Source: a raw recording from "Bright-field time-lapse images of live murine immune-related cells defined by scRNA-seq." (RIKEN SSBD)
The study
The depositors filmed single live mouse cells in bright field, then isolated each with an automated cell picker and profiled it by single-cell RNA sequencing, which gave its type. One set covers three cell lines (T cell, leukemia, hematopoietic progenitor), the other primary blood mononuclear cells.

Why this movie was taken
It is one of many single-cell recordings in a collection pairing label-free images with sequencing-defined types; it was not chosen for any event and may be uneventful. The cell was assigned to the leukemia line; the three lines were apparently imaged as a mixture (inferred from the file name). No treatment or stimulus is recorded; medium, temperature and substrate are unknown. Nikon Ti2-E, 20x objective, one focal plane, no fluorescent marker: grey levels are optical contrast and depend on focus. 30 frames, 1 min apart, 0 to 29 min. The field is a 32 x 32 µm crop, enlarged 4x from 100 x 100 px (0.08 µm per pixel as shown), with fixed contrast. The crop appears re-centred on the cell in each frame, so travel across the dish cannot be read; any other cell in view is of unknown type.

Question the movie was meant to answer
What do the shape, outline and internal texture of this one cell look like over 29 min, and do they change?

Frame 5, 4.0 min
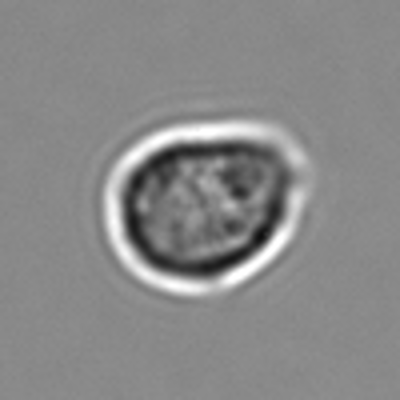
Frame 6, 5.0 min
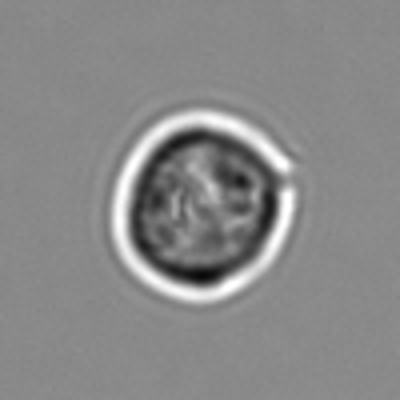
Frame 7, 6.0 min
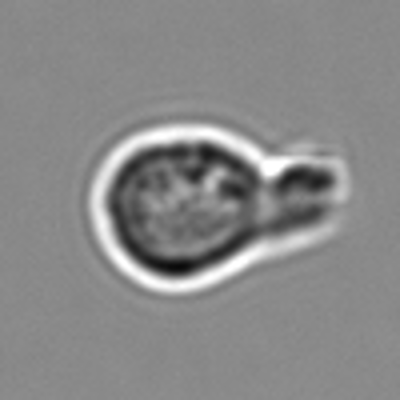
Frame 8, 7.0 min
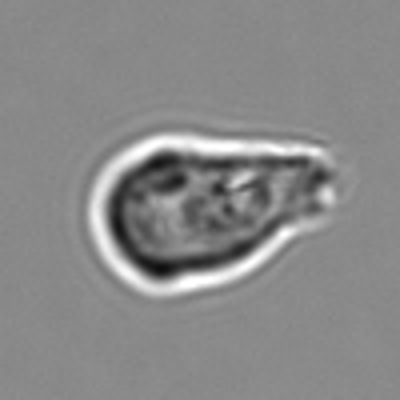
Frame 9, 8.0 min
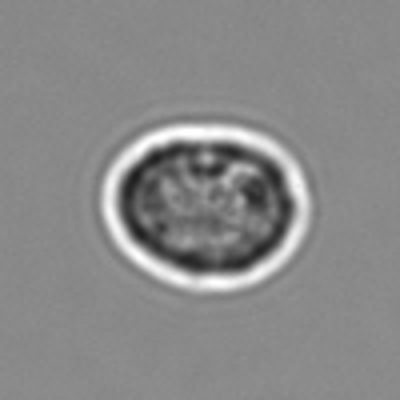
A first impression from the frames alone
Disturbed sites dwell in one sector of the edge for about six minutes, then relocate. Seen: taking the 6-7 min process direction as 0°, the disturbances at 2-7 min lie within roughly 20° of it. Those at 9-15 min lie mainly at about 80-140° (9 corner, 10 peak, 12 break, 13 process, 14 step, 15 peak). Those at 17-23 min lie on the other side, at about -25 to -105° (crescent, rim gap, lobe, knob, process, knob). Exceptions are the tiny point at 11 min, a fainter corner at 15 min, the fold at 16 min and the second break at 23 min. The notes treat these mostly as separate new sites or moving ones. Inference: a weak cortical zone may outlive individual outgrowths, giving short-term memory, with several failed or completed outgrowths from one domain before the domain moves. A slow tether or contact with the dish fixing the direction is an alternative. Angles are by eye and the grouping was made after looking.

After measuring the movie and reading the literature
Cell bulges last minutes; no lasting weak spot shown
In one leukemia cell each edge disturbance stays near one place for up to about four minutes, and over the whole movie the next one starts no closer to it than chance, so a lasting weak sector of the surface is not shown.

First what counts against a firm verdict. There is no cortex label, so the proposed cause cannot be tested. One cell gives 10-11 outgrowth episodes. One of the two settings tried inside the first reader's window favours memory between outgrowths (68° against 108°, six episodes, p=0.028; the other p=0.21).

The cell is mostly round and repeatedly opens its edge: a gap, lobe or process appears and is withdrawn. The first reader proposed that sites dwell in one sector for about six minutes, then relocate, perhaps because a weak patch of cortex outlives each outgrowth.

Measured angles agree with that reader for 2-23 min: about 0-20° at 4-7 min, 92-194° at 10-15 min, 262-344° at 18-23 min. Crescents at 348° and 290° precede outgrowths nearby, while a third at 32° does not.

The timing is simpler. Sites one minute apart are close (48° against 91°, 11 pairs, p=0.002); closeness is weak at 2-3 min (p=0.04) and absent at 3-6 min. This is what single outgrowths of one to four frames give. The three-sector pattern passes a plain shuffle only in the chosen window and not over the whole movie, where 25-29 min breaks it. A plain shuffle also destroys single-outgrowth persistence. When each outgrowth is kept whole and only its direction is randomised, the pattern is ordinary: p=0.31-0.37 in the window and 0.75-0.79 overall. Over the whole movie, successive outgrowths are no closer than shuffled ones (p=0.47-0.78). Those separated by an undisturbed frame average 99° or 85°, against 90° for chance.

A counter-clockwise travelling site over 0-20 min looked strong under a plain shuffle but not under the stricter one (p=0.17-0.27).

One-minute persistence is present in 4 of 5 other movies by rim profile. Memory between outgrowths is seen in 0 of 5. These are five cells of three lines, and I claim nothing wider.

A single focal plane hides outgrowths above and below the cell, and one-minute sampling can join or split them; both weaken the between-outgrowth tests. Re-centring does not alter angles by turning the image, though out-of-plane rolling is untestable.

The record says nothing on edge sites, and no paper was found. The nearest paper opened describes split and de novo pseudopodia in Dictyostelium; what remains new is only a one-cell description.

Conclusion: the angles are real, but their grouping needs nothing beyond outgrowths that persist across frames. A lasting weak sector is not supported, and not excluded. Many cells, faster stacks and a cortex label would decide.

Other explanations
1. Weak cortical sector outliving several outgrowths (first reader). For: cut-off 0.7 in the chosen window (p=0.028, 6 episodes), two crescents that precede outgrowths. Against: whole movie p=0.47-0.78, cut-off 0.6 p=0.21, sector test p=0.31-0.79 with outgrowths kept intact; 0 of 5 other movies. Needs a cortex label, not available. About 0.12.
2. Site travelling counter-clockwise at about 20°/min, 0-20 min. For: R 0.91, plain-shuffle p 0.005-0.01. Against: with outgrowths kept intact p=0.27 and 0.17; found after looking; 4-7 min stationary; fails at 22-29 min; no better out of sample than sectors (27° v 25°; 25° v 27°); no significant run in other leukemia cells (p≥0.07), weak runs at other slopes in HPC and T (p 0.02-0.06). About 0.04.
3. Whole-cell rotation. In-plane: interior correlation shows no steady turn, controls of 25° and 60° recovered, but real frame-to-frame correlations (0.2-0.6) often lie within the unrelated-frame range (95% 0.47), so this is weak evidence. Out-of-plane rolling cannot be tested. About 0.04.
4. Tether or dish contact: not testable, no dish coordinates. About 0.04.
5. Imaging artefact. One focal plane: outgrowths above or below the cell are missed or appear as internal crescents, so a site seen as new may be an old one. Re-centring removes travel but does not turn the image. The 1 min interval can join or split outgrowths. Fixed optical rim pattern small (0.89-1.04) and divided out; no duplicate frames; no averaging. Not the source of the 1-min clustering, but it limits the between-outgrowth tests. About 0.01.

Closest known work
Nearest: PMC2668753 (opened, passages read). In Dictyostelium, new pseudopodia split from the existing one (mean about 55°, alternating sides) or arise de novo in nearly random directions. Same: direction of successive protrusions without external cues, with de novo sites breaking memory. Differs: crawling amoebae, about 2000 pseudopodia, seconds. Left as new here: only a one-cell description in a mouse leukemia line.
PMC2808253 (opened, passages read): nocodazole-treated CCRF-CEM leukemia T cells with bleb-like protrusions, frequent turning and a kymograph of 'progressive blebs'. Differs: drug-treated human cells; no site statistics in the passages read.
PMC5532237 (opened for a word search, no match): abstract says cell geometry predicts bleb sites in rounded Dictyostelium under resistance.
PMC7028084 (opened, one irrelevant passage): abstract says moderate Arp3 loss affects the T-cell cortex and triggers blebbing.
PMC9337749 (opened for word searches, no match): review of bleb positioning.
PMC4632591 (opened for a word search, no match): bleb retraction model.
Bleb 'circus movement' is known to me from memory only; a check returned no direct paper.

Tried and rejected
- Three sectors: pass a plain shuffle in 2-23 min, fail over the full movie, and fail in both windows once outgrowths are kept intact.
- Episode memory: absent over the full movie and in the other movies; p=0.028 in one of two settings inside the chosen window.
- Constant-speed travel: plain-shuffle p 0.005-0.01, p 0.17-0.27 with outgrowths kept intact.
- T cell 16_76 episodes are farther apart than shuffled (128° v 94°); partly expected from the merging rule, not pursued.
- In-plane rotation: no sign, weak test.
- Fixed optical rim pattern: divided out.
- Outline detector: does not recover the 1-min clustering over the whole movie.

